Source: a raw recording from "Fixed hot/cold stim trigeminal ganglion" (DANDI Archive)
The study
Larval zebrafish with a nuclear calcium indicator in their neurons are imaged by two-photon microscopy while flowing water is warmed and cooled in a fixed sequence. The target is the trigeminal ganglion, which holds the head's somatosensory neurons; the study description also names the lateral hypothalamus.

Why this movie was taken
It is one of several planes (index 0) from fish 80, each with its own stimulus run; it was not chosen for what it shows. Fish: 5 days post fertilisation, nac -/-; Elavl3-H2B:GCaMP6s. Nuclei brighten as calcium rises with activity. 'vglut' in the file name may mean an unlisted second label. Single panel, 0.434 µm pixels; neighbouring brain and ganglia may be in view, and no structure is labelled. 198 frames, 0-1073 s, each averaging 5.4 s, so brief events are blurred. Fixed contrast, light smoothing, no motion or bleaching correction; sideways or depth shifts can mimic activity. View may be rotated or mirrored. Water temperature, roughly linear between points: 24.6 °C at 0 s, 18.3 at 76, 25.4 at 103, 24.0 at 135, 30.9 at 171, 28.8 at 195, 33.9 at 223, 32.0 at 318, 18.3 at 413, 18.0 at 498, 24.9 at 543, 25.5 at 626, 32.2 at 659, 32.3 at 735, 25.5 at 808, 24.2 at 869, 18.6 at 917, 18.0 at 969, 28.8 at 1021, 25.5 at 1052, 31.8 at 1073.

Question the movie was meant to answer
Does nuclear fluorescence in this plane change with water temperature and, if so, in which cells and when?

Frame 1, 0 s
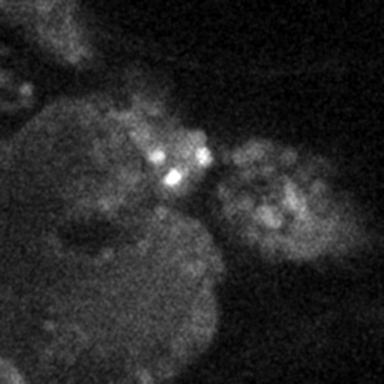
Sensory neurons of the larval head are being tested for how they encode water temperature. Trigeminal neurons send free endings into the skin of the head and axons into the hindbrain. In other zebrafish work, some respond to warming and others to cooling, probably through thermosensitive channels such as TRP channels, and hindbrain circuits turn these signals into swimming adjustments. Spiking admits calcium, which reaches the nucleus and brightens H2B-GCaMP6s over seconds, so the reporter follows sustained activity better than single spikes.

The broad, evenly dim tissue with a smooth margin is probably brain, its nuclei too dense to resolve well here. Against its edge sits a compact cell cluster, and beyond a dark gap lies a larger, looser oval group. Either could be cranial ganglion, the trigeminal being a candidate, but anatomy alone does not settle it.

At 24.6 °C, before the first cooling toward 18.3 °C, three nuclei in the compact cluster far outshine their neighbours, while the oval group holds a few moderately bright cells. Those three neurons may be tonically active, perhaps at this temperature, or simply express more indicator. One frame cannot separate these; brightness that follows the coming cooling and warming, without tissue displacement, would favour activity.

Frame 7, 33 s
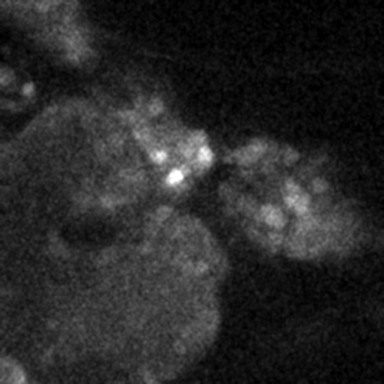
Cooling to about 23 °C has not yet driven a clear response in any resolved neuron. The three bright nuclei of the compact cluster stay far above their neighbours throughout, with only small frame-to-frame variation. A fall of about 1.5 °C therefore neither silences them nor visibly recruits more cells. So small a drop hardly tests whether they fire only near the starting temperature; tonic firing, high indicator expression or slow calcium clearance from the nucleus would all look the same so far.

In the oval group, several nuclei appear slightly brighter and more distinct, but neighbouring nuclei and the brain margin also shift a little and change in outline. A small change in depth probably explains this better than cold-evoked firing. Cold-sensitive neurons could still have a threshold below 23 °C, or respond too weakly or briefly for this nuclear reporter; the remaining descent to 18.3 °C is the better test.

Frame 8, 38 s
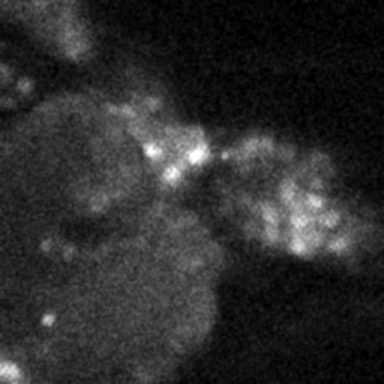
The fish has most likely moved within its mount, bringing a different layer of cells into the plane, so the brightening at about 22.6 °C cannot be read as a cold response. The brain margin and compact cluster shift together within one 5 s frame. In the oval group, the broad nuclei seen before give way to several brighter ones at new positions, and isolated bright cells appear within or beside the brain.

The compact cluster's three bright neurons remain recognisable, but the brightest dims while the other two hold, as expected if the plane now cuts them at different depths. Slow drift of the preparation could do this, but the abruptness fits a swim or struggle better; whether cooling provoked it is a guess.

Real cold-evoked calcium entry in the oval group may be mixed in. If the view stays here, brightness that follows the remaining cooling and later rewarming would reveal it.

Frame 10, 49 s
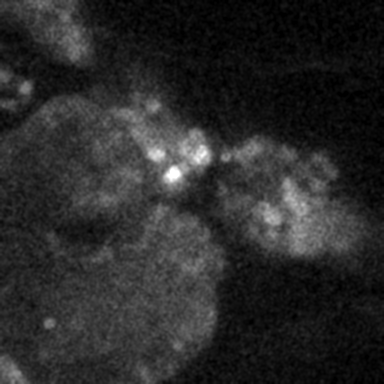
The larva is probably settling back after its movement, carrying the deeper or shallower cells exposed at 38 s out of the plane while the water cools to about 21.4 °C. The shift was abrupt, but this return takes about 10 s, as if muscle tone or the mounting gel relaxes slowly; that cause is a guess.

In the oval group, the bright nuclei at the far end do not simply dim: they blur into a diffuse glow, while other nuclei sharpen nearer the compact cluster. Isolated bright cells in or beside the brain fade too. In the compact cluster, the neuron that had dimmed is again the brightest, its neighbour toward the brain changes little, and the third resolves into several nuclei.

These opposite changes favour refocusing over a shared cold response. They also weaken the case for sustained cold firing behind the 38 s brightening, although a brief, adapting response, with nuclear calcium clearing over seconds, could still be hidden.

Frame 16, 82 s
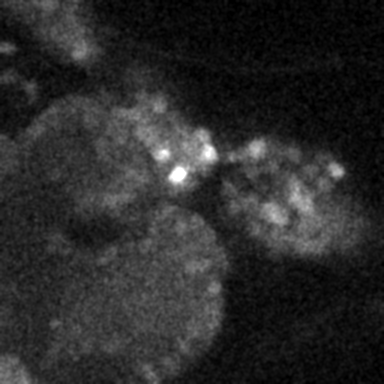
Two neurons in the oval group are probably responding to the cooling. On the outer edge facing the compact cluster, a diffuse patch resolves into a bright nucleus, rising by about 40% between 54 s (20.8 °C) and 71 s (18.9 °C) and holding through 82 s. Farther along that edge, a nucleus barely distinct at 49 s (21.4 °C) emerges by 54 s, strengthens steeply until about 65 s (19.5 °C) and stays bright. The group's central patches keep their brightness and fine texture meanwhile, unlike during the 38 s movement, so a change of depth explains this selective rise poorly. Cold-sensitive channels opening near 20 °C, with calcium building up in the nucleus, would fit.

A nucleus in separate tissue beyond the brain also brightens near 19 °C, so cold may be recruiting cells outside the oval group too.

Drift is not excluded: the compact cluster and brain margin creep sideways, and the farther nucleus first showed faintly only after the 38 s movement. The cluster's three bright neurons persist through the 18.3 °C minimum. Rewarming has reached only about 20 °C at 82 s, too early to test for recovery.

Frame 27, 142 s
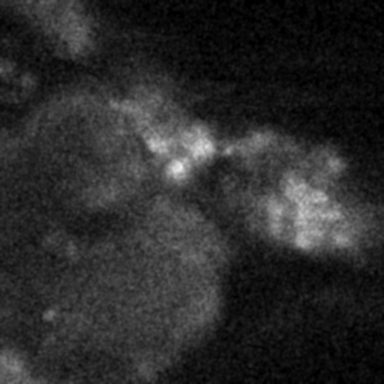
Two candidate cold-sensitive neurons in the oval group lose calcium signal as the water rewarms, the direction a cold response predicts. Between 82 and 103 s (about 20 to 25.4 °C), the nucleus facing the compact cluster fades back to its starting level and the outer-edge nucleus loses nearly half its brightness, while the group's two central bright patches keep their texture. The nucleus in separate tissue beyond the brain fades as well.

The first stays dim through 136 s. The second strengthens again by about a third up to 131 s, while the water cools slightly, from 25.4 to 24.0 °C. A simple cold threshold near 20 °C cannot explain that, but a neuron sensitive to falling temperature could; small depth changes remain possible, since a cell at the brain margin also fades.

By 142 s the larva has probably moved again. The brain margin blurs, the brightest compact-cluster neuron dims, many nuclei brighten at the oval group's far end, and an isolated cell in the brain stands out, much as at 38 s. That recurrence, once during cooling and now at about 26 °C early in warming, argues for the same tissue displacement rather than warm-evoked firing, though movement could hide a real response.

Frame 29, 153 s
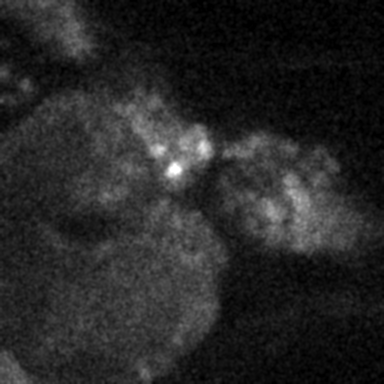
The larva is probably relaxing back from the movement at 142 s, returning much of the original cell layer to the plane while the water warms from about 26 to 29 °C. In the oval group, the far-end nuclei are still partly distinct at 147 s but have merged into a weaker, diffuse glow by 153 s, and the isolated brain cell dims and then disappears. Meanwhile the compact cluster's brightest neuron regains its tight, intense nucleus, and the brain margin sharpens.

The same recovery, over about 10 s, followed the 38 s movement during cooling. Its repetition under opposite temperature change strengthens the case for displacement and argues against sustained warm-evoked firing at the far end. A brief burst accompanying a swim, with nuclear calcium then clearing, could still contribute.

The outer-edge candidate falls to less than half its 131 s level by 153 s, as a cold-sensitive neuron should during heating, but the refocusing weakens that reading. No resolved neuron shows a convincing warm response yet; the remaining climb to 30.9 °C is the better test.

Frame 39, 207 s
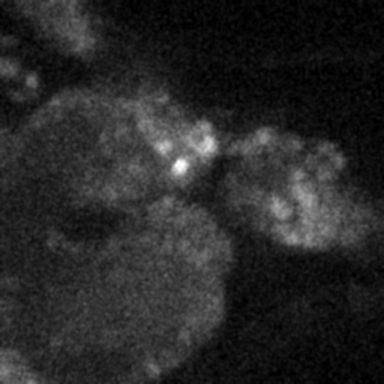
One neuron's calcium signal may follow warming, but its timing and tissue drift leave it doubtful. The water climbs to 30.9 °C at 171 s, dips to 28.8 °C at 195 s and is back near 32 °C by 207 s.

The candidate is a small nucleus on the oval group's brain-facing edge. It brightens to more than twice its earlier level by 169 s (30.9 °C), persists through 196 s, and by 207 s is weaker and hard to separate from the surrounding glow, though still about twice as bright as before heating. A warm-sensitive neuron could rise and decay slowly this way. However, it also brightened briefly at 131 s, near 24 °C, which a warm threshold does not predict, and it did not strengthen with the second rise.

Drift is evident: the compact cluster's brightest neuron blurs and dims at 163 to 169 s, then recovers by 180 s, and brain and both groups are displaced together by 207 s. Nuclei along the oval group's outer edge also become distinct from 191 s, but the earlier cold candidate there stays dim, as a cold-sensitive neuron should in warm water.

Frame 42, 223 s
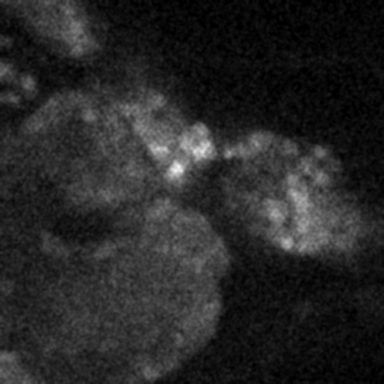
The oval group's candidate warm-sensitive neuron stays bright as the water climbs from about 32 to 33.9 °C, but tissue movement still controls how clearly it can be seen. Its small nucleus on the brain-facing edge is distinct at 212 s (about 33 °C), dimmer and blurred at 218 s and sharp again at 223 s, always at roughly twice the level it had before heating. Sustained signal near the peak is what a warm-sensitive neuron would do. The dip at 218 s, with heating uninterrupted, coincides with blurring of the whole group and need not be a loss of calcium.

At 218 s the group shifts away from the brain; by 223 s it has shifted back and several nuclei sharpen together at its outer end, at its tip beside the compact cluster, and inside the brain margin. Meanwhile the compact cluster's brightest neuron dims. These mixed changes suggest a new depth, probably from another small body movement, which could also have brought the candidate into the plane. No broad recruitment is visible at 33.9 °C; the slow fall to 32 °C will test whether the candidate stays bright.

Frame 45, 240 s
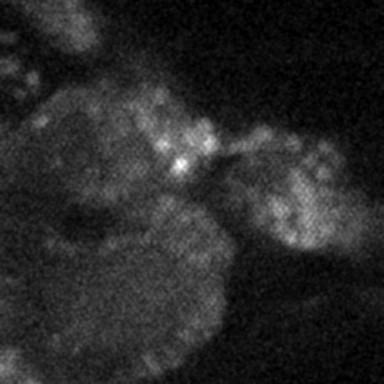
The oval group's candidate warm-sensitive neuron keeps most of its signal while the water stays near its peak, easing from 33.9 to about 33.1 °C. Its small nucleus on the brain-facing edge loses about a sixth of its brightness by 229 s and then stays near that level through 240 s, although the surrounding glow makes it look fainter. That is compatible with a neuron reporting warmth and adapting slightly.

Displacement explains the fluctuation at least as well. The compact cluster's brightest neuron regains its intensity as the candidate weakens, and a cell at the brain margin appears at 229 s, is lost at 234 s and returns at 240 s. By 240 s brain and both groups have shifted together, and the oval group's nuclei blend into a diffuse, slightly brighter far-end glow. That glow is therefore weak evidence for heat-evoked recruitment. The larva is probably still settling or moving slightly.

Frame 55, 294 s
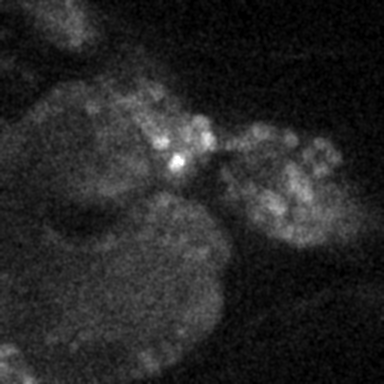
Most neurons show no sustained calcium response to the prolonged heat, although the water only eases from about 33.1 to 32.2 °C. The three bright neurons of the compact cluster stay bright throughout, as they did in the cold, so high indicator expression or firing at all temperatures could explain them.

In the oval group, the small nucleus on the brain-facing edge, the warm candidate, brightens again at 256 s and then fades gradually, irregular but clearly weaker after 278 s. A warm-sensitive neuron that slowly adapts could decline this way. Its decline also accompanies the plane's return toward its earlier position, so depth explains it equally well. A brain-margin cell likewise fades, partly returns at 267 s and is lost by 278 s.

From 278 s the larva is steadier. The central patches and outer-edge nuclei are clearer while the far-end glow is weaker, as expected of settling tissue. This calmer view offers a better baseline for the steep cooling after 318 s.

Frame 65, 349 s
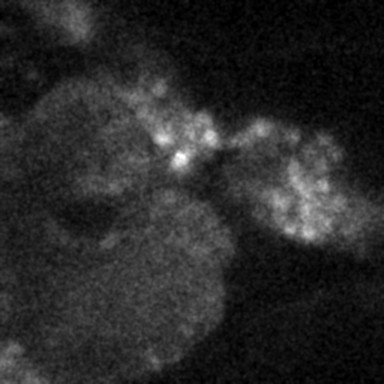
The larva has probably moved again, bringing another layer of the oval group into the plane about 30 s into the steep cooling. Through 338 s the view was nearly steady: the group's two central patches held their brightness as the water eased to 32 °C and then fell to about 30 °C. The initial cooling evoked no broad calcium rise. The outer-edge nucleus facing the compact cluster, a cold candidate since the first cooling, does become modestly brighter, but it first steps up at 316 s, just before cooling starts.

By 349 s (about 28.2 °C), many nuclei brighten across the oval group's far half and its bottom edge, while the central patches lose their outlines and the end facing the brain becomes smoother. The compact cluster's brightest neuron blurs slightly and the tissue shifts. A similar far-end pattern appeared at 38 and 142 s, during cooling and warming, so displacement explains it best. Cooling-evoked or movement-related firing could still add to it; brightness that persists once the tissue settles would support a real response.

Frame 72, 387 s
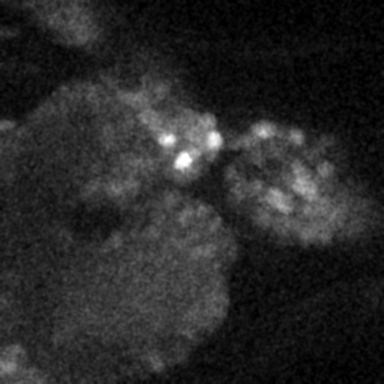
Steep cooling from about 28 to 22 °C now raises calcium in selected outer-edge neurons of the oval group. The nucleus facing the compact cluster, a candidate since the first cooling, is well above baseline from about 354 s (27 °C) and is 70 to 90% brighter than before cooling by 381 to 387 s. The next nucleus along the edge follows more slowly, rising by about a third. The central patches keep their brightness and texture, so this is selective, and a change of depth accounts for it poorly. Both fit neurons driven by falling temperature, the first responding well above 20 °C.

The far-end brightness behaves differently. Most of those nuclei fade by 354 s, one at the bottom edge lasts until then and weakens by 359 s, and the central patches regain their outlines. This is the same roughly 10 s recovery seen after the 38 and 142 s movements, so the larva is probably relaxing back to its earlier position.

Some sideways creep continues: brain and both groups move together, and an outermost nucleus fades. The compact cluster's neuron facing the oval group also brightens, which could be cold-evoked calcium or this drift.

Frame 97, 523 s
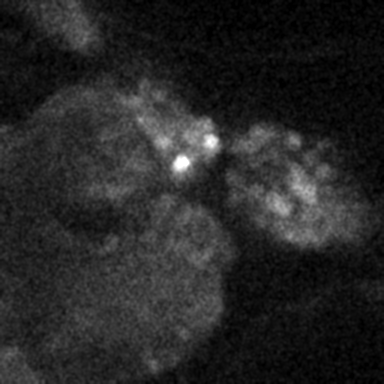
A set of neurons gives an adapting response to the cold. The oval group's outer-edge nucleus facing the compact cluster is already near its maximum, almost twice its level before cooling. As the water falls below about 20 °C, the next nucleus along that edge, two nuclei toward its far end and a nucleus in the compact cluster beside its bright neuron facing the oval group all strengthen, peaking near 430 s at 1.5 to 2 times baseline. Staggered onset suggests different thresholds or sensitivities to cooling. A nucleus in separate tissue beyond the brain also brightens, as in the first cooling.

The oval-group and cluster responders start to fade from about 436 to 470 s and lose half their rise by 452 to 479 s, although the water stays near 18 °C. They therefore report cooling, or adapt to cold, rather than hold a steady cold signal; nuclear calcium clearing as firing falls would fit.

Slow drift is a weaker rival: the group's central texture stays constant throughout, unlike during the larva's movements, though a slight tilt of the edge is possible. The cluster's brain-facing bright neuron dims progressively; depth could explain that. Rewarming to about 22 °C by 523 s recruits no obvious warm neuron.

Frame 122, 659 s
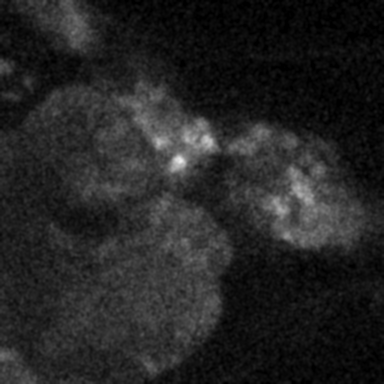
Rewarming from 22 to about 25 °C ends the cold responses: the oval group's outer-edge nuclei return to baseline, the nucleus nearest 523 s brightness fading by about a quarter by 588 s and staying dim. The two central patches keep their texture.

A small nucleus on the oval group's brain-facing edge instead brightens as the water reaches 25 °C, peaks at about 545 to 556 s and fades by about 630 s. It was the warm candidate near 31 to 34 °C, but it was already rising in the cold at 512 s and had flared near 18 °C at 414 s, so spontaneous firing or small shifts explain it as well as rewarming.

From 648 s, during the rapid climb through 30 °C, the larva shifts: the oval group blurs, its far end brightens at 654 s, and cells appear beyond the far brain margin. By 659 s (32.2 °C) the compact cluster's bright neurons have dimmed and a nucleus beside the one facing the oval group stands out. Its own signal rises only by about a tenth, so it is mostly uncovered by its dimmer neighbours. Warm suppression of those neighbours is possible, but displacement is likelier because the change is abrupt and shared.

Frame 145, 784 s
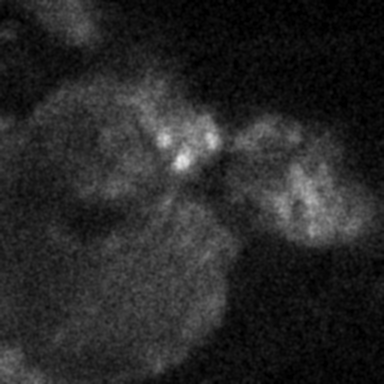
The oval group's neurons show no sustained calcium rise during the hold near 32 °C. Its two central patches largely keep their signal through 741 s, and the compact cluster's brightest neurons remain bright with large frame-to-frame variation. The cluster nucleus that became distinct at 659 s does not hold: it merges into its surroundings by 681 s, is only faintly resolved at 719 s and is lost by 784 s. Two small outer-side nuclei in the oval group are clearest at 703 to 719 s, then fade, with temperature constant while they emerge, so they probably reflect small shifts.

Cooling begins at about 735 s. An outer-edge nucleus that responded to the previous cooling brightens by about a third at 741 to 757 s, while the water is still near 31 °C, and stays raised through 779 s with the central texture steady. The compact cluster's brain-facing neuron also strengthens. This favours neurons that sense falling temperature, not only cold itself.

At 784 s (about 28 °C) the outer central patch lengthens and brightens toward the bottom edge and the brain-facing patch loses its outline. The cluster's brightest neuron elongates and the brain margin shifts within a frame, so this is probably another body movement.

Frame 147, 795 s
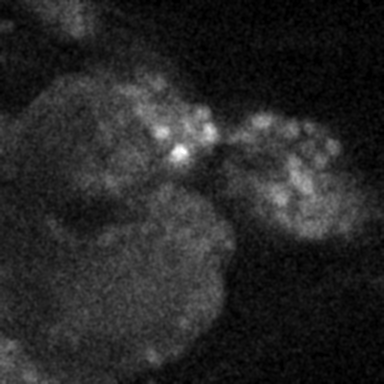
The larva has probably shifted again, so the plane now cuts a different layer of neurons along the oval group's outer side as the water cools from about 28 to 27 °C. At 790 s, a bright nucleus stands out near the tip facing the compact cluster, and a row of small nuclei emerges along that edge. By 795 s the group's far-end glow has weakened and its two central patches have regained their outlines, so the brightening seen at 784 s did not last even while cooling continued. That argues against a sustained cooling response there.

The compact cluster's brightest neuron becomes compact again, one of its edge nuclei separates, and cells sharpen at the brain margin as all the tissue moves together, which favours refocusing. The bright tip nucleus lies where a neuron brightened during both earlier coolings. It doubles at once with the shift, then weakens somewhat by 795 s but stays about half again as bright as at 784 s. Cooling-evoked calcium may contribute, yet its sudden onset together with the shift means that this interval alone cannot separate activity from a change of depth.

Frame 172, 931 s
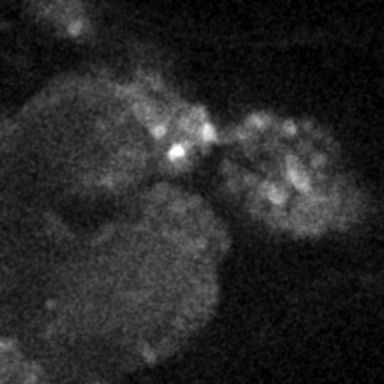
Cold again recruits selected neurons, while the oval group as a whole shows no broad calcium rise. During slow cooling from 27 to about 24.2 °C, the row of outer-edge nuclei fades toward the far end, and the nucleus facing the compact cluster settles slightly. After 869 s the water falls steeply, and by 915 to 931 s, near 18.5 °C, that nucleus brightens by about a quarter and the next one along the edge by about half, becoming compact and bright. Both responded to the previous cooling. The two central patches keep their brightness and texture meanwhile, so a change of depth accounts for this poorly.

A nucleus in separate tissue beyond the brain brightens over the same period, as it did near 18 to 19 °C in both earlier coolings, so it too is a cold candidate. A small cell inside the brain also appears; what it reports is unclear.

The two far-end nuclei of the outer edge and the cluster nucleus that strengthened at 409 to 430 s barely change now. Their cold response is not reproduced, perhaps because the plane has shifted or this cooling is shorter. Rewarming after 969 s should test whether the responders fade.

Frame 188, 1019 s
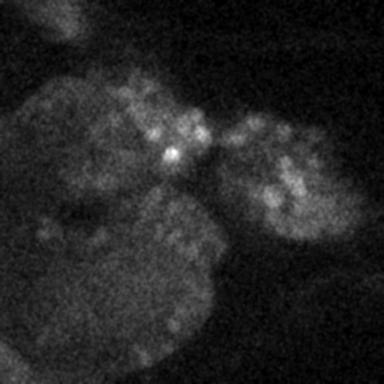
The oval group's cold responders fade by the end of rewarming. The second nucleus along the outer edge peaks at 937 s and is already weaker by 959 s with the water still near 18 °C, as an adapting neuron would be. The nucleus facing the compact cluster holds until 975 s, then returns to baseline as the water warms through 20 to 28 °C, and the nucleus in separate tissue beyond the brain dims over the same period. The central patches persist and keep their texture through 1002 s, so this loss fits falling calcium better than drift.

Warming also brings a different set of changes, clearest by 1019 s (28.7 °C). The compact cluster's brightest neuron and the one facing the oval group dim, while a nucleus beside the latter stands out. A similar pattern accompanied the rapid heating at 659 s. That nucleus gains only about a tenth in brightness, so it is mainly uncovered as its neighbours dim. Warm suppression of those neighbours is possible, but all the tissue shifts together and cells appear inside the brain; heating may displace the preparation reproducibly. A small nucleus at the oval group's tip, nearer the cluster than the cold responder, strengthens slightly from 991 s.

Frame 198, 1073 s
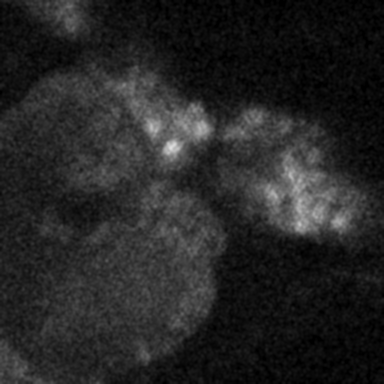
The larva has probably moved once more as the water heats rapidly to 31.8 °C. By 1073 s, many nuclei brighten in the oval group's far half and along its bottom edge, its central patches lose their outlines, the compact cluster's brightest neurons dim, and all the tissue shifts. This far-end pattern also appeared at 38, 142 and 349 s, during both cooling and warming, so displacement remains likelier than warm-evoked calcium entry. The recording ends before persistence could test a real response.

Earlier, cooling to 25.5 °C reverses the 1019 s pattern: the compact cluster's bright neurons strengthen, the nucleus beside the one facing the oval group merges into its surroundings, the oval group's tip nucleus weakens and the brain cells fade. Cooling-activated neurons could do this. The bright neurons stay strong at 1062 s, when the water has rewarmed to 27.7 °C, about a degree below its 1019 s value, so they do not simply follow temperature; calcium lag, or thermal or slow tissue displacement, could account for the difference.

The outer-edge cold responders stay at baseline here. This small, mild cooling, which never falls below 25 °C, does not visibly drive them.

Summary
Trigeminal neurons send free endings into the skin of the head and carry thermal signals to the hindbrain. In other zebrafish work, some respond to warming and others to cooling. Their firing admits calcium, which slowly brightens nuclear GCaMP6s. Here the probable brain lies beside a compact cell cluster and a larger oval group; either could be the trigeminal ganglion.

Three coolings to about 18 °C (76, 413 to 498 and 917 to 969 s) brightened a few neurons, chiefly on the oval group's outer edge. In the second, five nuclei, four on that edge and one in the cluster, reached 1.5 to 2 times baseline, then lost half their rise while the water stayed at 18 °C. The group's central patches kept their texture. Abrupt changes at 38, 142, 349 and 1073 s instead brightened the group's far end as the tissue shifted. The first three reversed within about 10 s, so the larva probably moved.

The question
Yes, in a few cells. The best candidate is the outer-edge nucleus facing the compact cluster: it brightened by about 40%, 90% and 25% in the three coolings and returned to baseline on warming. It rose from about 27 °C in the second cooling. The next nucleus along the edge joined the second and third coolings and rose slightly at 741 to 757 s as cooling began near 31 °C. Two far-end nuclei and a cluster nucleus responded clearly only in the second, below 20 °C. A nucleus in separate tissue beyond the brain brightened in all three colds. Two neighbouring planes of this fish contain outer-edge neurons with the same cooling responses, which supports activity over drift, although edge tilt is not excluded.

No warm response is convincing. A brain-facing nucleus was bright from 169 to about 290 s in warm water but also flared at 18 and 25 °C. The cluster nucleus distinct at 659 and 1019 s gained only about a tenth while its neighbours dimmed. Brain fluorescence fell by about 1% per degree of warming, so small opposite-to-temperature changes need not be calcium.

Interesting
First, the cold responders faded during a constant 18 °C, with half-fall at 452 to 479 s. They could encode the fall in temperature and adapt, or calcium handling could change in the cold. I am fairly confident of the fading; rate and level could be separated by cooling at different speeds to the same end point.

Second, they joined in sequence, the cluster-facing nucleus near 27 °C and others below about 20 °C. Different thresholds, through different channels or skin depths, could give a graded cold code. Confidence is moderate because not all repeated at the third cooling; fast volumetric imaging with cell tracking would test it.

Third, the far-end pattern recurred at 38, 142, 349 and 1073 s while temperature was changing, but weaker versions also came near steady temperature, as at 261 and 556 s. Struggles, some perhaps triggered by thermal change, could explain it. I am fairly confident of displacement but not of a trigger; tail tracking, a calcium-insensitive nuclear label and constant-temperature controls would help. The cluster's brightest neuron reaches the display ceiling, so its apparent constancy cannot be judged.

